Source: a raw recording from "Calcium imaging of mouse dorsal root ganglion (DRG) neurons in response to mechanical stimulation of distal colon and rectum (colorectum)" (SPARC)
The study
Colorectum, spinal nerves and T12 to S1 DRGs are kept connected ex vivo in 32-34°C Krebs solution. The colorectum is stimulated mechanically (distension, mucosal shear), then chemically, to characterise its sensory neurons and map them across ganglia.

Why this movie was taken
One of many recordings made across ganglia, mice and stimuli; not chosen for what it shows and may be uneventful. T12 DRG of mouse 20200702 (female, 29.9 weeks, saline group). VGLUT2 sensory neurons express GCaMP6f (brighter when calcium rises); widefield, greyscale. The file name suggests graded distension (15 to 60 mmHg steps), not confirmed; 'Lyr3' is probably a focal layer. Only a small share of the neurons serve the colon. Top: fluorescence as deposited, reduced in size. Bottom: same field, aligned, each spot's rise over baseline relative to its surroundings (black none, white 4%), lightly smoothed; it hides field-wide changes, and focus shifts, movement or debris can light it up. Rings or crescents during shifts are probably dust. 175 frames, one in 12 of 2100, so brief events can be missed. No time stamps (complete recordings last about 30-35 s); stimulus onset and scale not recorded.

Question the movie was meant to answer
Do any neurons in this ganglion change their calcium signal during the recording, and if so which and when?

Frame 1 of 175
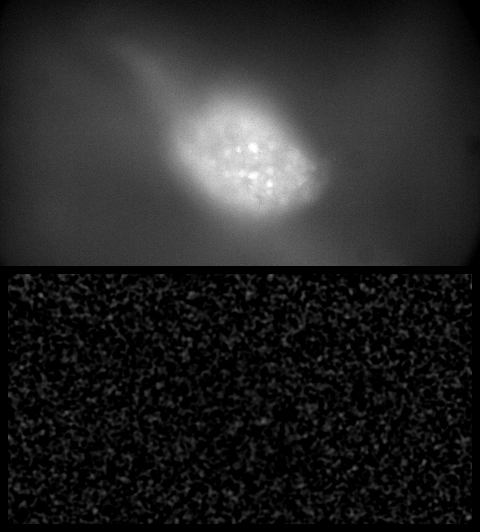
This T12 ganglion houses the cell bodies of sensory neurons, each sending one axon branch to the periphery and another to the spinal cord; the paler strand tapering away from one end of the ganglion is probably its attached nerve or root. In colorectal afferents generally, stretch or shear opens mechanosensitive channels in the endings, and the resulting spikes travel toward the cord and can also invade the soma, where voltage-gated channels admit calcium. GCaMP6f in the VGLUT2 neurons reports that entry, rising within tens to hundreds of milliseconds and fading more slowly, so the soma serves as a readout of what the gut wall feels. The experiment asks which neurons, if any, respond to the colorectal stimulus; most cells here should serve other tissues and stay silent.

Most neurons show no activity at this moment. About a dozen somata near the centre and toward the blunter end are brighter than their neighbours, but a single frame cannot separate high resting calcium from strong GCaMP expression or better focus, and much of the remaining glow probably comes from cells above and below focus. The one exception is a soma-sized spot in the rise map beside the brightest soma, just above the speckle, which could be a small neuron already slightly raised in calcium.

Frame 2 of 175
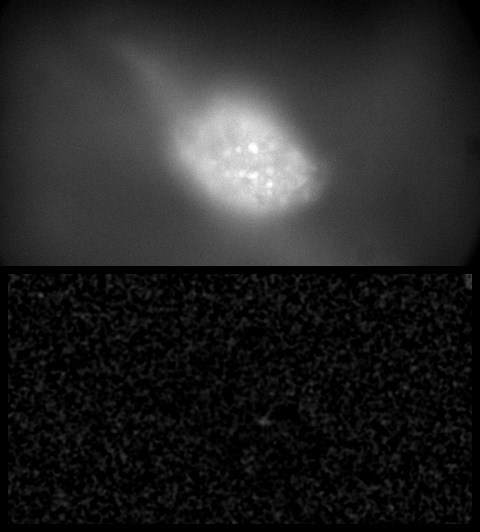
One small neuron beside the brightest soma probably carries a slightly raised calcium level while the rest of the T12 population looks at rest. Its spot in the rise map, the size of a small cell body, was already there in the previous frame, and its GCaMP6f fluorescence is raised by between one and two percent. A neuron firing a few spikes, perhaps spontaneously, could give this, since nothing shows that a stimulus has begun.

Movement is an unlikely cause, because the ganglion keeps its position between the two frames and the other somata keep their relative brightness. In two other recordings of this ganglion at other focal layers, a soma at the same place also brightens and dims, and its position follows the tissue, which favours a neuron over dust. A compact area farther toward the blunt end is darker than its surroundings; it could be a cell with low calcium at present.

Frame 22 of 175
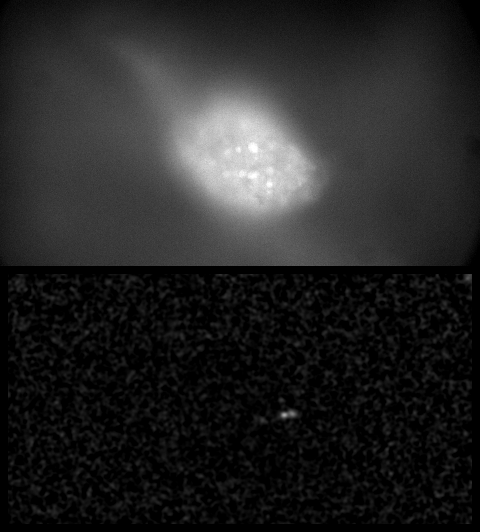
Three small neurons change their calcium in turn over this interval. The one beside the brightest soma fades by frame 5, builds again from about frame 12, peaks near frame 18 at roughly 2.5% and is falling now. As it falls, two touching soma-sized spots on the blunt-end side of the brightest soma light up. The outer one, nearer the margin, had been darker than its surroundings and begins to climb at frames 15 to 16; the inner one follows at 17 and is now almost 4% up. That climb takes about a second if this recording has the usual length, slow for a single spike and more like GCaMP6f summing a spike train.

The same rises are measurable in the fluorescence. The tissue around these cells stays in place to within a small fraction of a soma, and the first cell's spot does not travel toward the others, so sliding tissue or debris explains this poorly. A soma at the inner position also fires a comparable transient in another recording of this ganglion at a different focal layer. The other somata show no rise, and no stimulus can be assigned to these changes.

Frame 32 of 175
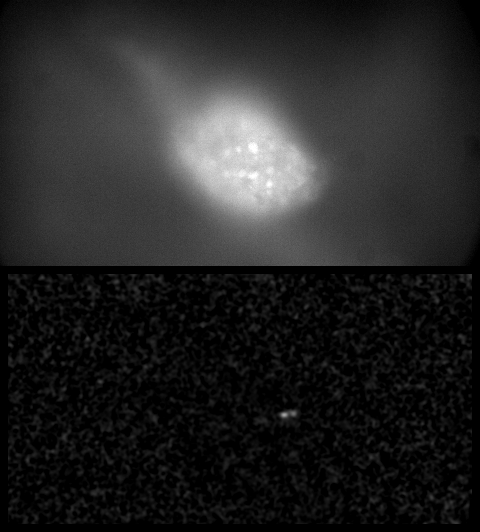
The inner and outer neurons near the blunt-end margin keep a raised calcium level instead of returning to baseline. The inner cell peaks near frame 25 at a little over 4% and has sagged to about 3.4% by now; the outer cell stays about 2% above its later average, or 5% above its dark starting level. If the recording has the usual length, they have been clearly raised for nearly two seconds since frame 22. GCaMP6f usually falls substantially within that time after a brief burst, so this probably means continued firing, as in a slowly adapting afferent, or slow calcium clearance from the soma. The inner cell's slow sag would fit a discharge that adapts.

The two spots stay separate and fixed, which fits two neighbouring neurons better than one cell split by noise, and argues against drifting debris. The neuron beside the brightest soma returned near baseline by about frame 25, ending an episode of two to three seconds; only a faint flicker near frame 31 follows. No other neuron has joined in.

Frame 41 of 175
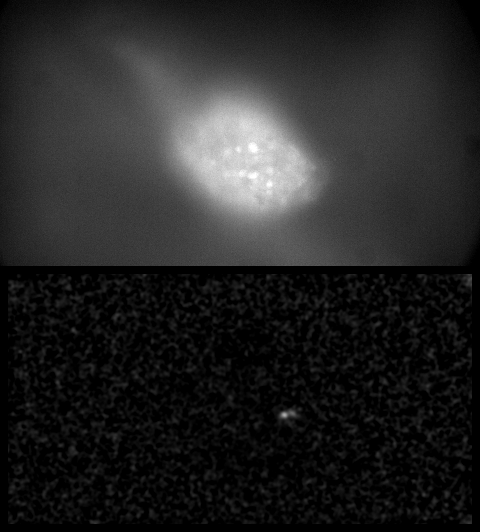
The two neurons near the blunt-end margin still carry raised calcium, now for more than three seconds since frame 22 if the recording has the usual length, and no other soma has joined them. The inner cell holds at 3 to 4%, while its outer partner looks dimmer and more diffuse by the current frame, a difference still close to the flicker between frames. If the partner's dimming continues, the two would be behaving independently, favouring separate firing or calcium clearance in two neurons.

A single brief burst now explains the plateau poorly; sustained firing or slow clearance in the soma fits better. A lasting tissue shift fits badly too, since the tissue around the pair has not moved measurably and the inner cell lies where the ganglion's brightness changes little from place to place. The faint glow at one far corner of the rise map was already present in the first frames, so it is unrelated to this response. The cause of the firing remains unknown.

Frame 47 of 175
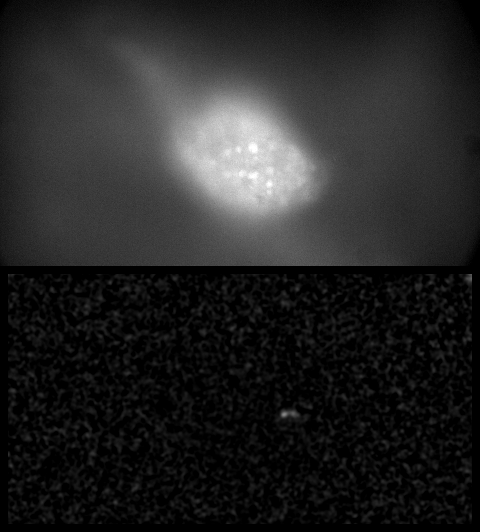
The inner neuron is losing calcium after its long plateau, while its outer partner holds. The inner cell was at 3 to 4% through frame 43, then began an uneven fall from frame 44 and is now between 2 and 3%. The outer cell dipped by about 1% at frames 42 to 43 and has recovered, so that dip was brief or flicker.

The first cell may be firing less as its ending adapts, with pumps and mitochondria clearing soma calcium faster than it enters. The decline is modest over about a second, slower than GCaMP6f's usual decay after firing stops, so some spiking or slow calcium clearance would have to persist. The different timing favours two neurons over one. The change is in the fluorescence itself while the surrounding tissue stays put, so a shift across one cell's edge is unlikely. No other neuron has joined in.

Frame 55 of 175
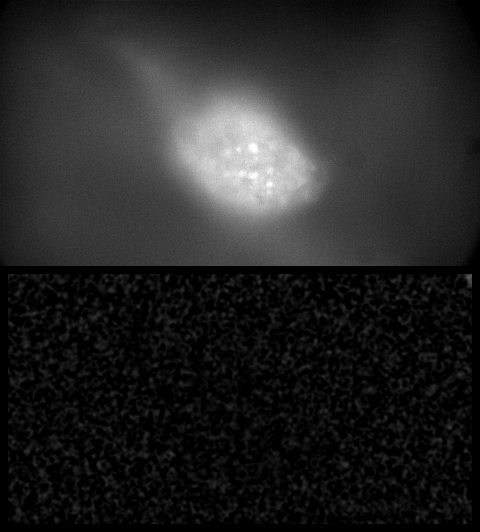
Both neurons near the blunt-end margin lose their raised calcium in this interval, but not in step. The inner cell declines first, passing half its plateau near frame 49 and reaching baseline by about 56. The outer one weakens only partly and flickers around 1% until frame 53, then drops steeply through 54 to 55. The inner cell was above half its peak for five to six seconds if the recording has the usual length.

Falls like these fit firing that stops or drops sharply, after which pumps and mitochondria clear calcium from the soma and GCaMP6f releases its own. The staggered endings support two neurons with overlapping but separate discharges over a single cell. The outer cell does not sink all the way back to the dark level it had before frame 15, so some calcium may remain, or its starting level was unusually low.

No displacement of the surrounding tissue accompanies the rise or the fall that would produce changes of this size, and the far corner's glow outlasts both. No other neuron has responded.

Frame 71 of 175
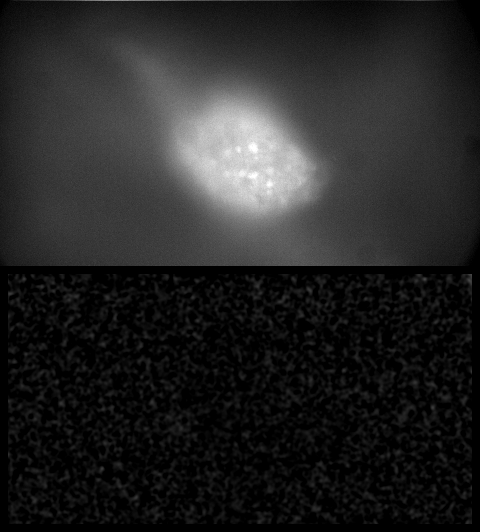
The T12 neurons have stayed quiet over roughly three seconds, if the recording has the usual length, and the pair near the blunt-end margin has not clearly become active again. In the rise map both sites remain close to the speckle. The inner neuron's fluorescence is back at its starting level, so its soma has cleared the calcium gained during the plateau. The outer one wavers by about 1% around a level still above its dark start, without a second burst.

A faint, diffuse patch at the ganglion's margin on the strand side shows at frames 66 and 71, but it barely exceeds the flicker and does not keep one exact place, so noise is likelier than a neuron starting to fire. The bright central somata keep their relative intensities, consistent with stable resting calcium or strong GCaMP expression. With no stimulus timing, this silence cannot distinguish an unstimulated gut from a ganglion with few colorectal neurons in focus.

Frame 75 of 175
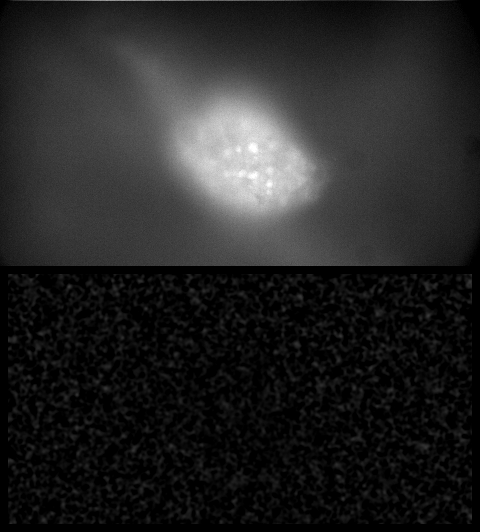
No T12 neuron visibly took in calcium over this interval, well under a second if the recording has the usual length. The faint signal at the strand-side margin was still present at frames 71 to 73, barely above the speckle, and faded after that. It never sharpened into a clear soma-sized spot, so it gives no support for a neuron beginning to fire. Noise is the likeliest source, although a weak signal from a deep, out-of-focus neuron cannot be excluded.

The pair near the blunt-end margin remains silent, and the bright central somata keep their relative intensities. This quiet says only that no sizeable, lasting response occurred in the neurons in focus; a spike or two, or a brief event between the sampled frames, could go undetected.

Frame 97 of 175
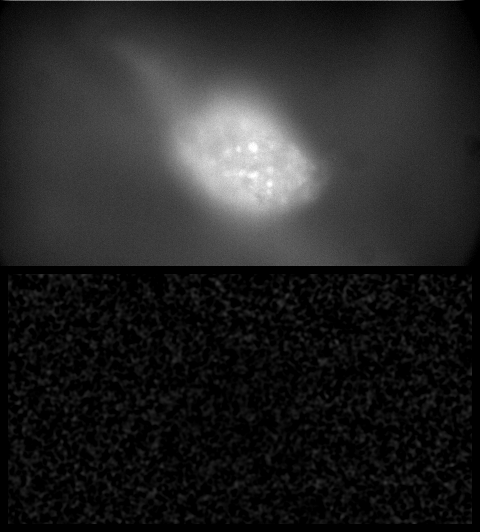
The T12 neurons remained quiet for about four more seconds, if the recording has the usual length, apart from a first hint of renewed signal in the outer neuron near the blunt-end margin. The inner neuron has now been silent for some seven to eight seconds since its plateau ended, so its response stands as a single unrepeated episode in this recording so far. A colorectal afferent driven by repeated distension steps would be expected to respond more than once, so this cell may have fired to one passing stimulus or spontaneously.

The outer neuron's site in the rise map brightens slightly over the last three frames and is only just reaching the top of the speckle, too little to call a response. The central somata show no change in sharpness or relative brightness beyond frame-to-frame noise, so the calcium level of the other cells in focus appears steady. The strand-side margin has not brightened again.

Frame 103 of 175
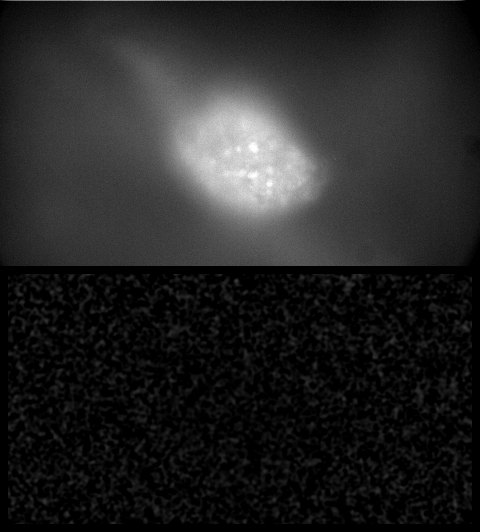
The outer neuron near the blunt-end margin probably makes a small, brief calcium rise in this interval. A faint spot at its site, already forming at frame 98, is strongest at frames 99 to 100, clearly above the speckle, and is lost by 102. That is about a second or less if the recording has the usual length. In the fluorescence the rise is around half a percent, so a few spikes would be enough to explain it, and noise is not fully excluded. The inner neuron gives no matching rise, so its soma stays at rest while its neighbour flickers.

The central somata keep their positions, sharpness and relative brightness, with no sign that other cells have been recruited. The whole image had shifted very slightly before this interval, but it stays still while the spot comes and goes, so movement does not account for it.

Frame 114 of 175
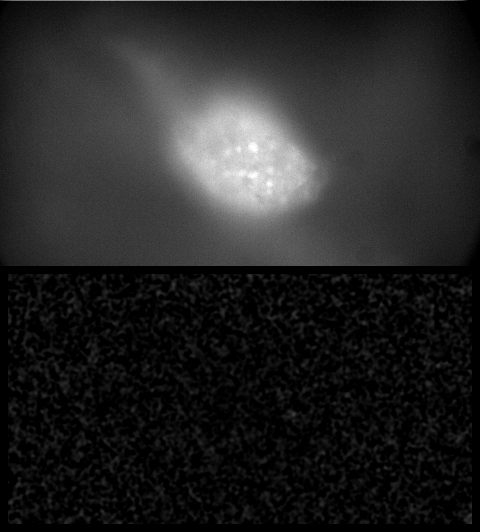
The outer neuron near the blunt-end margin is taking in calcium again. After a quiet start to this roughly two-second interval (if the recording has the usual length), its soma-sized spot emerges in the rise map at frames 109 to 111 and is still in the same place at 114. It lies exactly where the outer of the two earlier spots lay, and the inner site stays at rest, so this is one member of the pair acting alone.

Renewed low-rate spiking, with GCaMP6f summing a few calcium entries, could produce this gradual onset. The rise is small, about 1% in the fluorescence, but the spot is the strongest over the ganglion in every frame from 112. The tissue is not moving while it grows, which argues against a shift at the ganglion's sloping edge. The other neurons remain quiet, so activity is confined to a single cell.

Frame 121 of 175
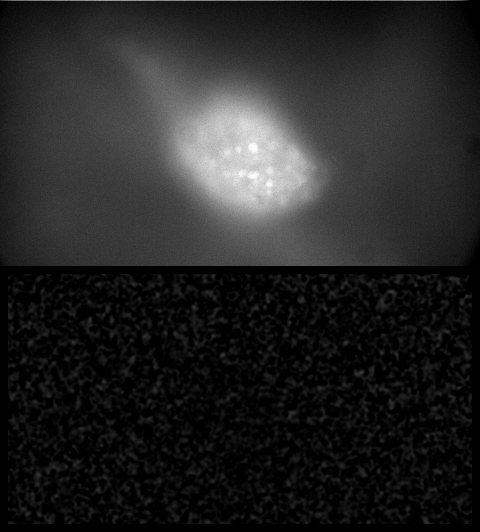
The outer neuron near the blunt-end margin peaks and begins to clear the calcium it has been gaining, completing a slow, small transient. Its soma-sized spot in the rise map brightens at 115, is strongest around 116, remains at 117, weakens by 119 and is close to the speckle by 121. In the fluorescence it peaks at roughly 2%. Counting its gradual onset, the episode lasted two to three seconds, if the recording has the usual length.

A build-up and fall over several frames at one place fits GCaMP6f reporting a short burst or low-rate train of spikes, with pumps and mitochondria then removing the calcium. The inner neuron stays at baseline throughout, so the two cells that were raised together earlier can act separately, which argues against one cell or an obligatory coupling between neighbours.

The image shifts very slightly at frame 116, but the rise began well before and survives correction for it. The other neurons stay quiet, and whether the colon triggered this episode cannot be told.

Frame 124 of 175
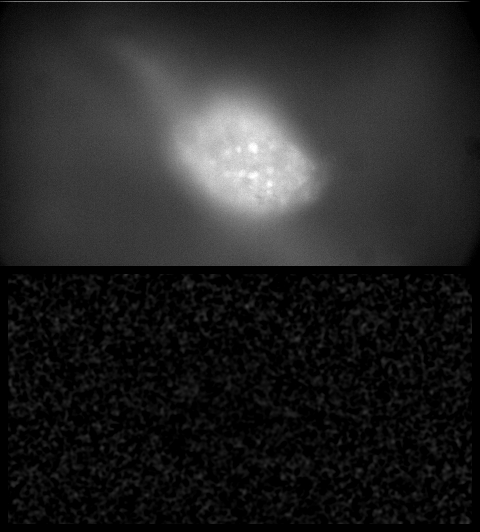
The T12 neurons are quiet over this interval, roughly half a second if the recording has the usual length, and no soma shows a calcium rise that builds or holds. The outer neuron near the blunt-end margin sits at or barely above the speckle through 124, with no clear rebound. If its episode was a short burst, firing has stopped or slowed to a rate this recording can hardly resolve, and most of the calcium it gained has been cleared. The inner neuron remains at baseline.

Nothing above noise appears elsewhere over the ganglion, including at the strand-side margin. The bright central somata keep their relative intensities, giving no sign that other cells have been recruited.

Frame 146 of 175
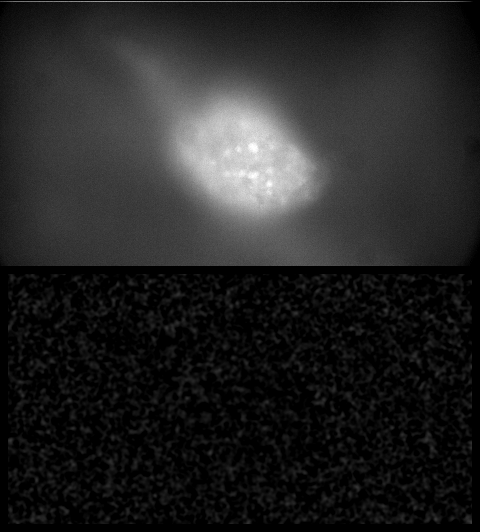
The T12 neurons stay largely at rest for about four more seconds, if the recording has the usual length, and no soma shows a new rise as large as the earlier ones. The outer neuron near the blunt-end margin keeps a faint residual signal until about frame 131, just above the speckle and roughly half a percent in the fluorescence, and then sinks toward the noise. That tail could be slow calcium clearance after its last episode or a few further spikes. The inner neuron shows no second episode, and the neuron beside the brightest soma stays silent.

A few spikes in a small or deep cell would be lost in the speckle. The whole image jumps by a tiny step several times between frames 125 and 136 without changing any soma's brightness, so these jumps are not responses. With no stimulus timing, this silence could mean an unstimulated gut or few colorectal neurons in focus.

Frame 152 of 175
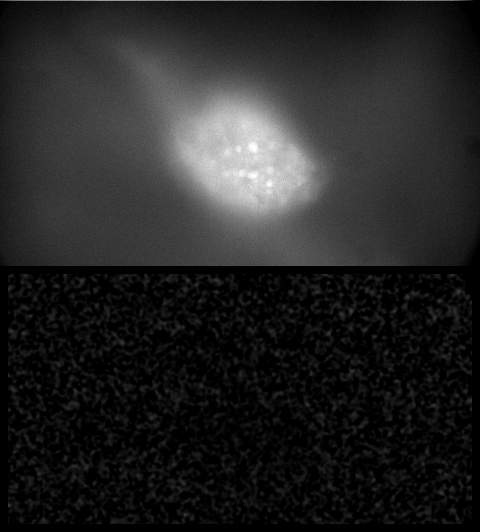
The T12 neurons remain at rest for about another second, if the recording has the usual length, with no soma-sized calcium rise at any site. The rise map holds only speckle that rearranges from frame to frame, including at the sites of the three neurons that were active earlier. The inner neuron has now been silent for more than sixteen seconds and the outer one has lost its residual signal, so neither shows the lingering or renewed calcium entry that continued firing would produce.

The image makes one small step at frame 149. No soma lights up at that step, which shows that movements of this size do not by themselves produce a spot like the earlier ones at the inner neuron or beside the brightest soma.

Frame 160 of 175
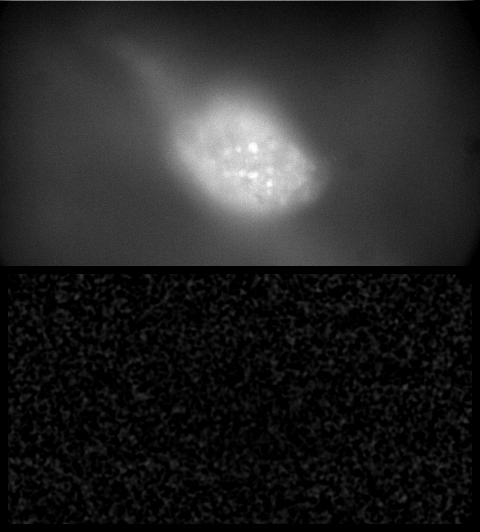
The T12 neurons did not visibly change over this interval, roughly one and a half seconds if the recording has the usual length. No soma in focus shows a calcium rise that builds and holds; the rise map contains only speckle that rearranges between frames, over the ganglion and outside it alike. The outer and inner neurons near the blunt-end margin and the one beside the brightest soma all stay silent, so their soma calcium is probably at rest, with entry and clearance in balance.

The bright central somata keep their positions and relative brightness. Their brightness without any rise fits strong GCaMP expression or steady resting calcium rather than changing bursts of firing, although the few brightest are at the top of the display range, where a small rise could not be seen in the fluorescence. Sparse single spikes or events between the sampled frames could still have been missed.

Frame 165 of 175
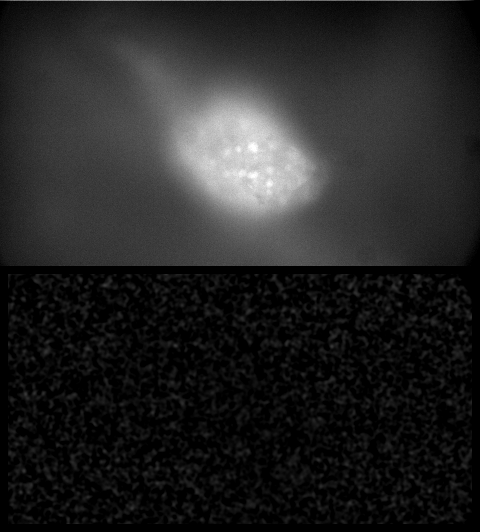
The T12 neurons stay at rest through this interval, about a second if the recording has the usual length, and none shows a calcium rise that builds and holds. The rise map contains only faint speckle that rearranges from frame to frame, no stronger over the ganglion than over the background, where there are no labelled cell bodies in focus.

The outer neuron near the blunt-end margin has now been silent for several seconds since its last episode, too short to say whether it would fire again. The bright central somata keep their positions and relative brightness, so no other cell has been recruited. This quiet leaves three small neurons as the only cells seen to change: the pair near the margin, and the one beside the brightest soma.

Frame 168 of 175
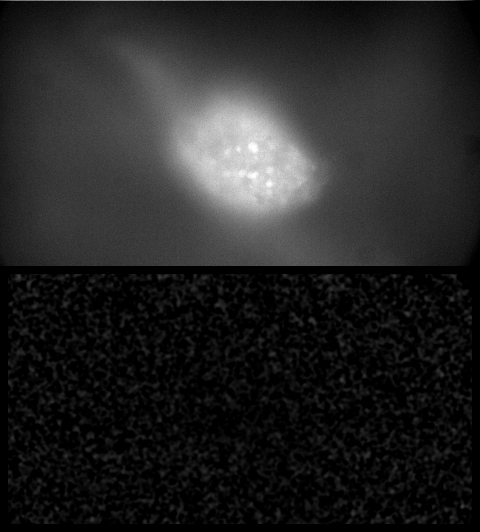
The T12 neurons did not visibly change over this interval, about half a second if the recording has the usual length. No soma shows a calcium rise that builds and holds. The rise map contains only speckle that rearranges between frames, including at the blunt-end margin, where both neurons remain silent.

The central somata keep their sharpness and relative brightness within frame-to-frame noise, so neither focus nor resting calcium has changed measurably. The stretch is too short to say more than that no sizeable response began in the neurons in focus; one or two spikes in a small or deep cell could still be hidden in the speckle.

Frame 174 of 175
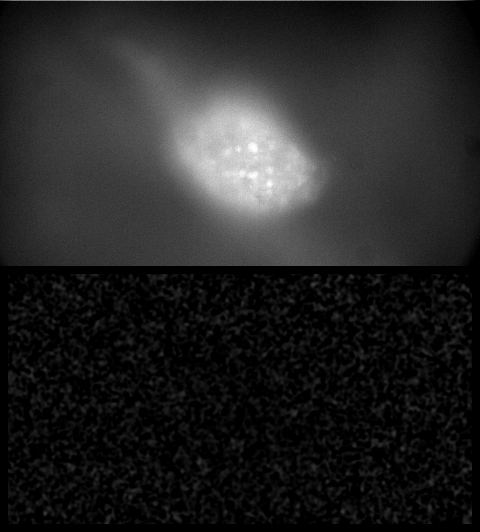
The T12 neurons end the recording almost at rest: over this last second or so, if it has the usual length, the only change is a faint brightening at the outer neuron near the blunt-end margin from about frame 172. It is barely above the speckle, so it could be a few spikes or noise. The inner neuron and the one beside the brightest soma stay silent.

Across the movie, then, three small neurons changed their calcium. The one beside the brightest soma was slightly raised at the start and rose again from about frame 12 to 24. The inner neuron near the margin held a plateau of several seconds, from 17 to about 55, and the outer one rose with it from about 15 to 54, then rose alone from about 109 to 122. The first two recur in other recordings of this ganglion, which makes them the surest. Such sparse activity fits a T12 ganglion with few colorectal neurons in focus, though without stimulus timing none of it can be tied to the gut.

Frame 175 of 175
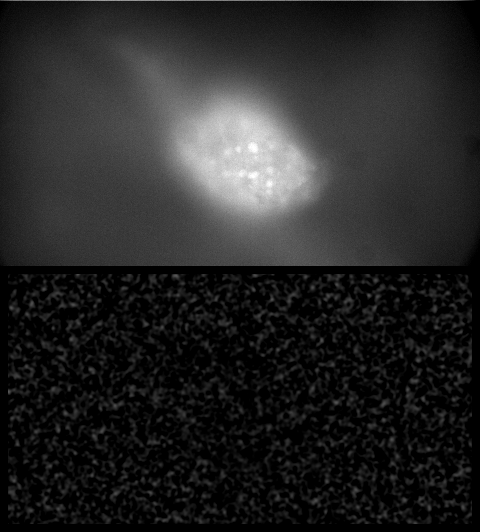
The T12 neurons did not visibly change in this final step, about a fifth of a second if the recording has the usual length. The speckle in the rise map is slightly stronger at 175, but equally so over the background, where no labelled somata are in focus. It is therefore noise, probably from less averaging at the end of the recording, rather than many neurons taking in calcium together. The outer neuron near the blunt-end margin is the brightest point over the ganglion, but so little above this noise that it cannot be called a response.

The bright central somata keep their relative intensities, so they finish much as they began, consistent with strong GCaMP expression or steady resting calcium. One step is too short to reveal a slowly building response, and it leaves the earlier rises in three small neurons as the only clear activity.

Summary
Colorectal afferents have their cell bodies in ganglia such as this one. In general, stretch or shear opens channels in their endings, spikes can invade the soma, and calcium entering there brightens GCaMP6f until it is cleared. Times below assume a 30-35 s recording.

Nearly all T12 neurons in focus stayed at rest; three small ones did not. A neuron beside the brightest soma was slightly raised in the first frames and rose again from about frame 12 to 24 (about 2-5 s), peaking near 18 at about 2.5%. As it fell, two touching neurons near the blunt-end margin rose. The inner one started at 17, reached about 4% by 25, sagged, and fell from 44 to reach baseline near 56 (about 3-11 s in all). The outer one left an unusually dark starting level at 15-16, held a plateau, weakened partly and dropped at 54-55. The outer one then rose alone by up to 2% from about frame 109 to 122 (about 19-24 s), strongest at 116, after a fainter flicker at 99-100. The other somata kept their relative intensities, and the ganglion ended nearly quiet.

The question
Yes: the neuron beside the brightest soma (frames 12-24), the inner neuron near the margin (17-55) and, less surely, the outer one (15-54, and again 109-122) changed their calcium signal. The rises are visible as changes in the fluorescence itself, are compact and soma-sized, and occur while the surrounding tissue moves far too little to produce them. In other recordings of this ganglion at other focal layers, the inner neuron (one recording) and the neuron beside the brightest soma (two) brighten again at the same place in the tissue, which makes dust or debris unlikely. The outer neuron did not clearly repeat there and lies on a steeper part of the ganglion's edge, so it is less certain.

No other neuron showed a lasting rise, but single spikes, deep cells and events between sampled frames could be missed. Without stimulus timing, none of these rises can be tied to the colorectum.

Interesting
1. The inner neuron stayed raised for several seconds and then fell, which suggests sustained firing that stopped. In an earlier lumbosacral study, distension steps lasted 5 s, low-threshold muscular afferents responded to every step and high-threshold ones to all noxious steps (PMC6513768). A single plateau fits neither pattern well, and in the other recording the same cell fired much later after the start, so it may be spontaneous or driven by something else. Confidence is low, because the stimulus onset is unknown. Full-rate traces aligned to a pressure record and repeated steps would test it.

2. The inner and outer neurons rose almost together but ended separately; the outer later rose alone, and in the other recording the inner did. They are therefore probably two cells sharing an input for a time rather than one cell or an obligatorily coupled pair. Neuron-to-satellite-glia coupling was absent in 3-month-old mice but present from 8 months (PMC9916822), so weak coupling at this animal's age of about 7 months is not excluded. Confidence is moderate for two cells, very low for coupling. Confocal or two-photon imaging and a gap-junction blocker would test this.

3. The brightest somata showed no rise. They may express more GCaMP, hold higher resting calcium or be unhealthy, and probably many serve other tissues. The three brightest reach the top of the display range, so for them the fluorescence cannot exclude a small rise; for the rest its absence is fairly certain, its cause not. Ratiometric calcium imaging, high potassium as a control and retrograde tracing from the colon would distinguish these.

